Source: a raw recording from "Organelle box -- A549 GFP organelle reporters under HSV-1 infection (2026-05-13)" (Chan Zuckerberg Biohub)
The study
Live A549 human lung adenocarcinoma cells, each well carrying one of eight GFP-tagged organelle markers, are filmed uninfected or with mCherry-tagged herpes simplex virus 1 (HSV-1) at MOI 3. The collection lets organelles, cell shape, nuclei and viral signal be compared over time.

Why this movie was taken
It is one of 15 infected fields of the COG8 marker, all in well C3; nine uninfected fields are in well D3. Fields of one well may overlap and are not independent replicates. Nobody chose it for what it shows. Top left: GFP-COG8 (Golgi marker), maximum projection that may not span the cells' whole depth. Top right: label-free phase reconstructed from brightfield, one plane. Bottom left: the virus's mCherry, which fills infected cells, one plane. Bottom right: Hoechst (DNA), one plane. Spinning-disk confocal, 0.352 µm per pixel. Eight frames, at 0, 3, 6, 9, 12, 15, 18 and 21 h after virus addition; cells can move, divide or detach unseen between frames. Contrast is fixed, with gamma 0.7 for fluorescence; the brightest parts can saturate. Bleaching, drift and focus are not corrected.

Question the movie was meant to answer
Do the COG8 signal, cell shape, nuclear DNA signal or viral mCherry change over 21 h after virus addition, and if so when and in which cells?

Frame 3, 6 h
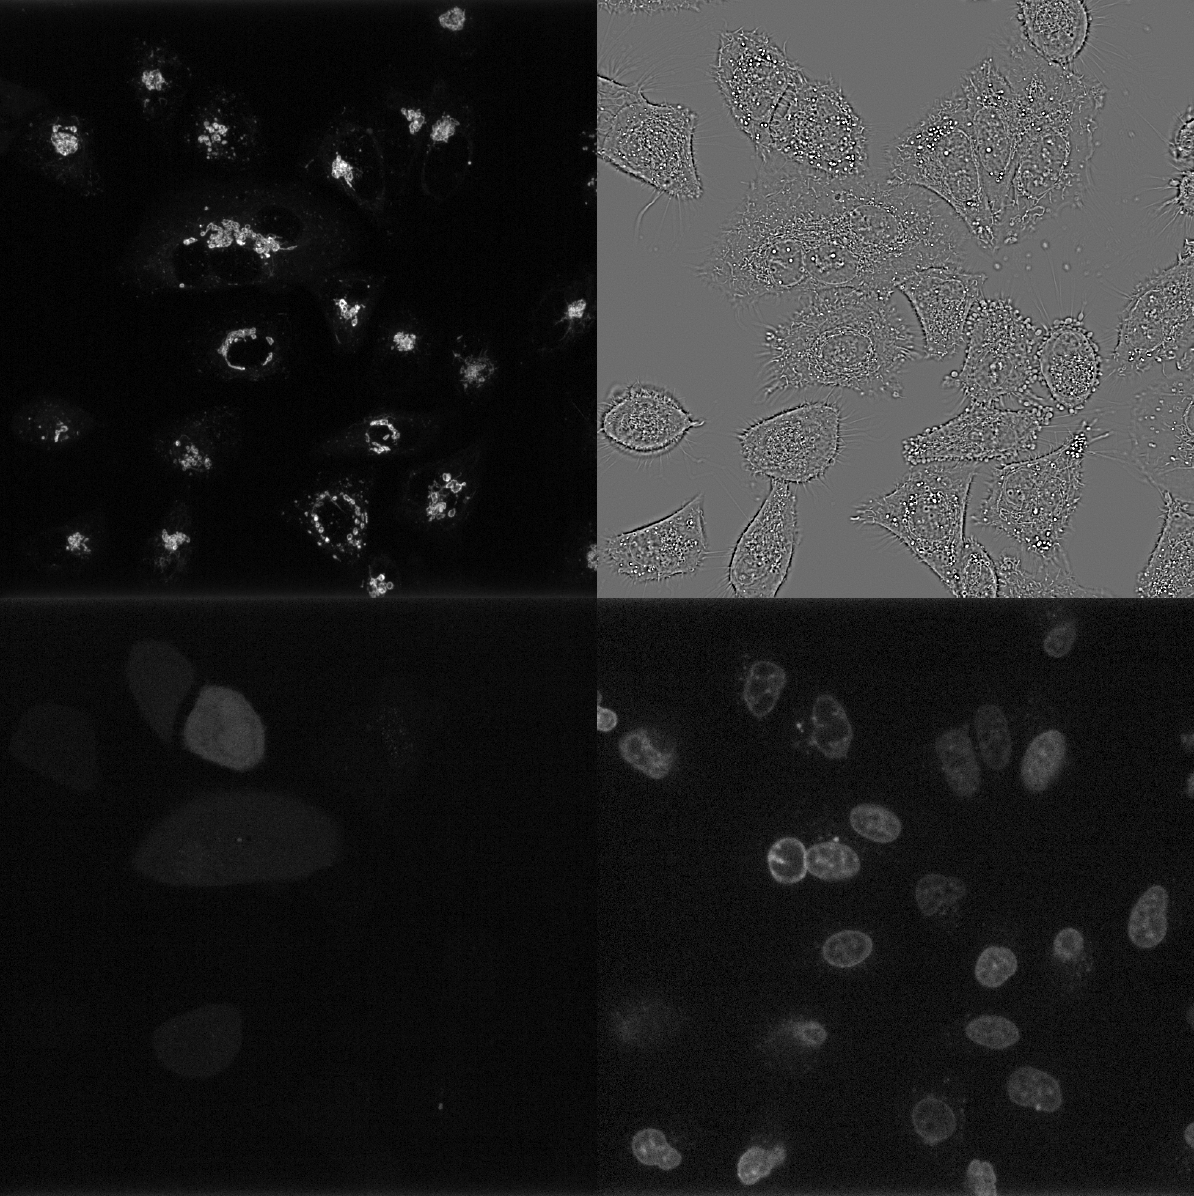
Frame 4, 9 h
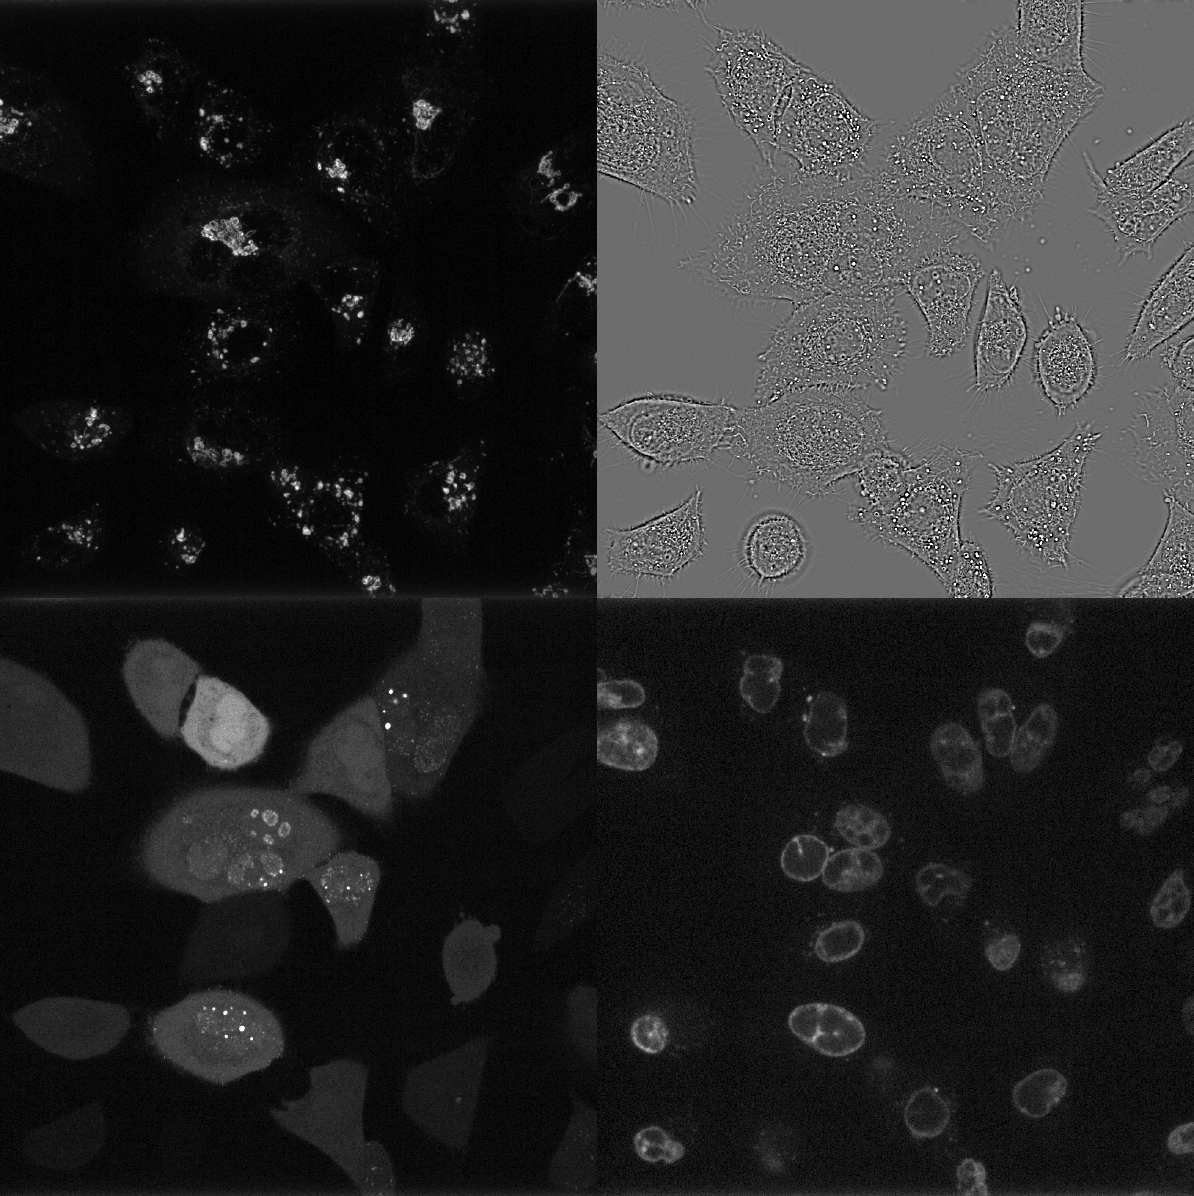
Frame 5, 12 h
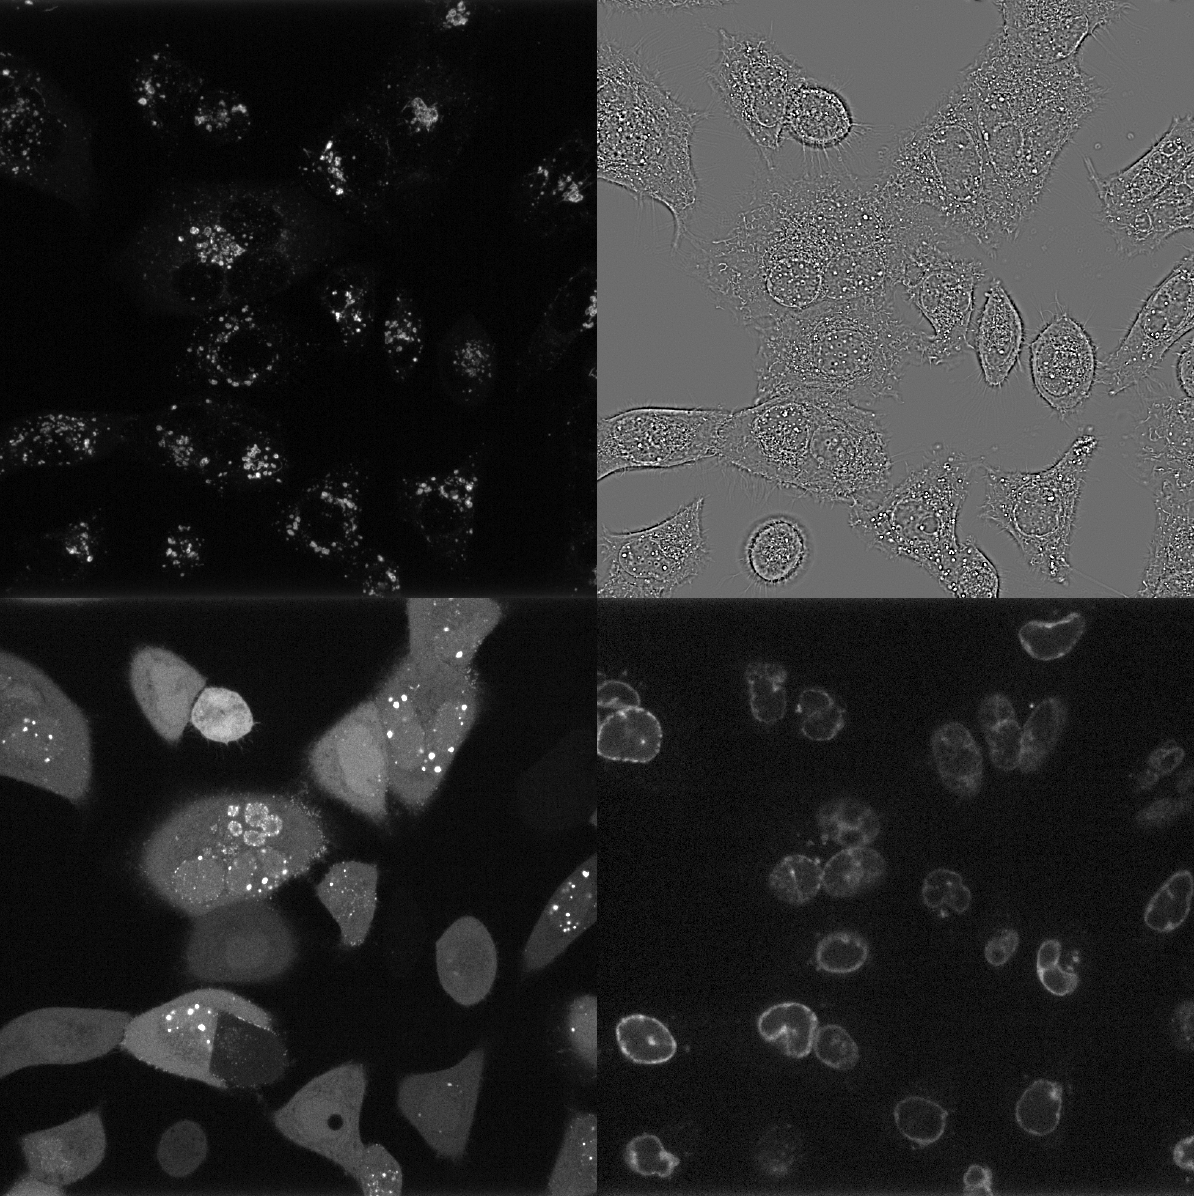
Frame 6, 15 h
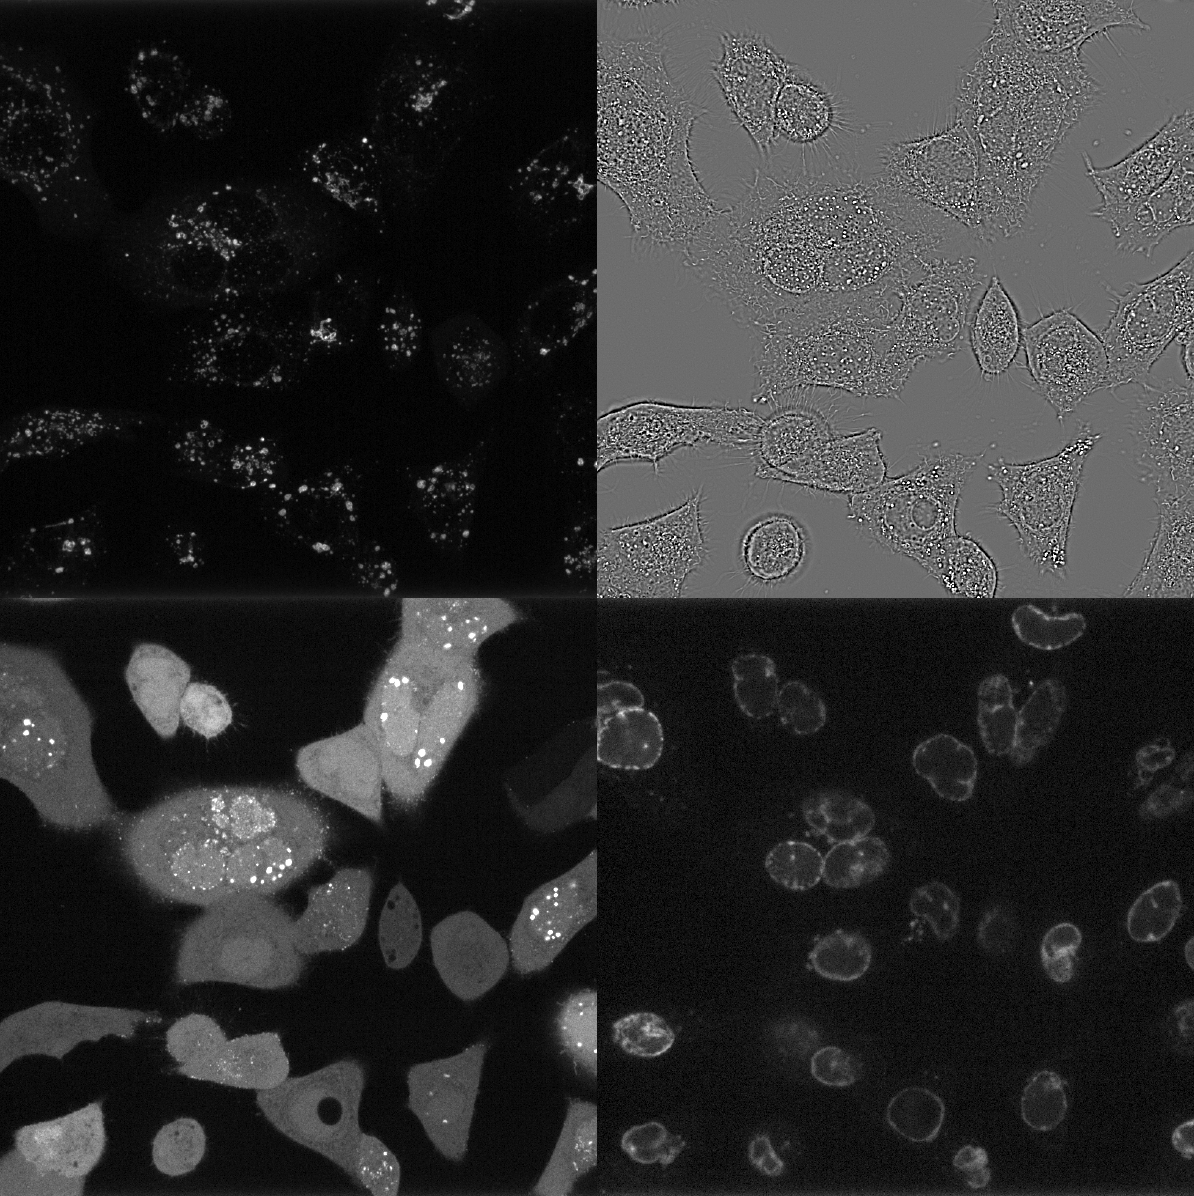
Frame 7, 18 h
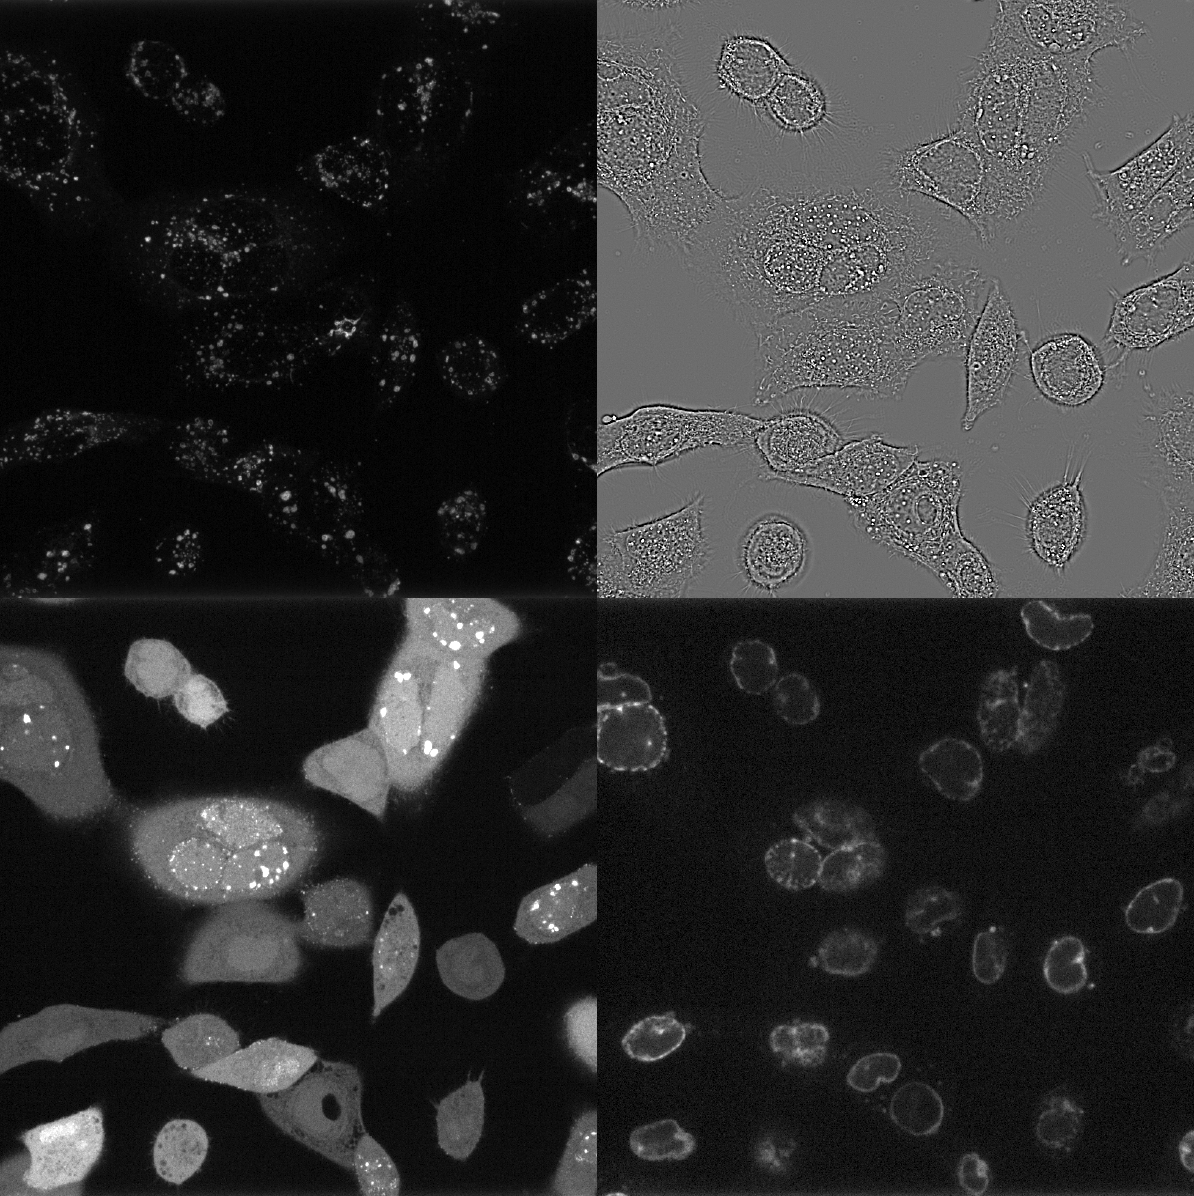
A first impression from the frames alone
Hollow mCherry shells form first, turn granular, then merge into one large body. Seen: several separate rings with dim centres at 9 h are larger and beaded at 12 h, become one large and a few small bodies at 15 h, and form one granular mass at 18 h. Other nuclei make solid spots instead. Established: HSV-1 replication compartments can coalesce. Inference: the viral mCherry product sits on the surface of compartments it does not enter, so the shells may mark assembly at the compartment edge; aggregation around another nuclear body is possible.

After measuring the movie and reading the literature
Viral protein outlines pockets that merge into one
In one nucleus of one multinucleate herpes-infected cell, the virus's red label outlines several small DNA-poor pockets, and over about nine hours these pockets enlarge, fill in and appear to join into one mass.

First, what is missing: no replication, viral DNA or nucleolar marker, no named fusion protein, and one plane every 3 h. Cause and true fusion are therefore untested.

Herpes simplex virus copies its DNA in nuclear replication compartments that enlarge, join and push chromatin outward. The question is whether one nucleus shows viral mCherry as hollow shells that later merge.

In that one nucleus it does. At 9 h there are four main bodies and a small one; the two largest are clearly hollow, with rims of 95 and 83 against centres of 53 and 50 and no saturation, while the others are near the resolution limit. By 12 h there are about six larger beaded shells by eye, by 15 h one large and a few small bodies, by 18 h one mass with a flat profile. The strict ring detector accepts two shells at 9 h and one at 12 h. Rims are uneven from the start, so hollow-then-granular is too neat.

The Hoechst channel links the bodies to DNA-poor pockets: 13 of 13 hand-placed bodies are lower in Hoechst than their surroundings, though only 7 of 13 pass a random-placement test singly and the large 15 h body barely differs (0.95). Whole-nucleus anticorrelation lies outside the rotation null at all three times, narrowly at 12 h. Growth from tens of µm2 to most of the nucleus does not suit nucleoli. Coalescing replication compartments remain the best reading, but crowding or tilt in one plane could imitate a merger. The panels are single planes, so projection did not make the rings; contrast display did not either.

The claim that the protein stays outside is not supported. Both clear shells have centres brighter than nucleoplasm, more than simulated empty shells give unless axial blur is about 3 µm or worse.

Clean shells were found in 0 of 3 other infected movies, two of which overlap; the one detector hit there was a spot cluster. A weaker, visually judged relative, granule-rimmed lobes that fill and merge, occurs in two nuclei of one cell in those overlapping fields. The uninfected movie has no mCherry.

The nearest paper opened, PMC3432071, places tagged VP26 beside but not on ICP8 and describes tag-dependent aggregates, a plausible account of the solid spots in other nuclei. What is left is a live border-then-filled sequence in one nucleus. The idea that a lagging nucleus receives late protein from advanced neighbours is an untested lead from two cells. This is a good-looking example of a known process.

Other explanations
(a) Label round nucleoli: about 6%. For: nucleoli are Hoechst-dark. Against: bodies grow from tens of µm2 to most of the nucleus. No nucleolar marker.
(b) Optical or display artefact: about 2% for the shells. Against: no saturation at 9 h, gamma undone, complete rims in two bodies, matching holes in a separate channel. mCherry and Hoechst are single planes, not projections, so a projection did not make the rings.
(c) Fusion-protein aggregates unrelated to replication: about 7% for the shells; likely for the solid spots in neighbours. For: PMC3432071. Against: the shells' match to DNA-poor pockets.
(d) Apparent merging from rotation, vertical shift or separate bodies crowding in one plane: about 15%. One plane every 3 h cannot show a fusion event; stricter thresholds still split the 15 h body.

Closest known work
Nearest opened: PMC3432071 (passages): tagged VP26 in HSV-1; ICP8 and capsid proteins occupy very similar nuclear regions, close but not co-localised at higher resolution (stated as not shown); tag-dependent nuclear aggregates that are not replication compartments. Differs: fixed cells, no time course of shells filling.
PMC6546242 (passages): review; compartments grow, move and coalesce (citing Taylor 2003, Chang 2011). Same growth and merging; no late-protein shells in the passages read.
PMC6832731 (passages): VP5 moves from nuclear periphery to centre and partly back as chromatin marginalises; population averages.
PMC5755504 (passages): review; nucleocapsids accumulate in replication compartments.
PMC5773220 (passages): an mCherry-VP26 HSV-1 exists, used for incoming capsids.
PMC7948757 (passages): live VP26-eYFP/gM-mCherry, on cytoplasmic capsids and Golgi.
PMC4826541 (passages): STED of ICP8 and genome.
PMC13757682 (passages): review of nuclear remodelling; nothing on shells in the passages read.
PMC3102408 and PMC3269065: tried, not in the open collection.
Left as new: only the live sequence border-enriched, then filled, in one nucleus.

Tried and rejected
Threshold segmentation could not count touching bodies at 12 and 15 h; visual counts used. Hoechst nucleus masks at 12 and 15 h were notched, weakening those correlations; two C3_8 nuclei at 9 h (-0.52, -0.61) lie just outside their rotation nulls (-0.46, -0.44), supportive at most. Ring detector: finds the two obvious 9 h shells but only 1 at 12 h, so its zeros elsewhere exclude only similarly clean shells; its 15 h hit in the main movie is at (272,277), in the lower-right nucleus among bright spots, and its C3_8/C3_6 hit is a spot cluster. 9 h gallery judged by eye, unblinded, with debris and split nuclei. Phase gave no nucleolar outline. Five uninfected movies not opened.

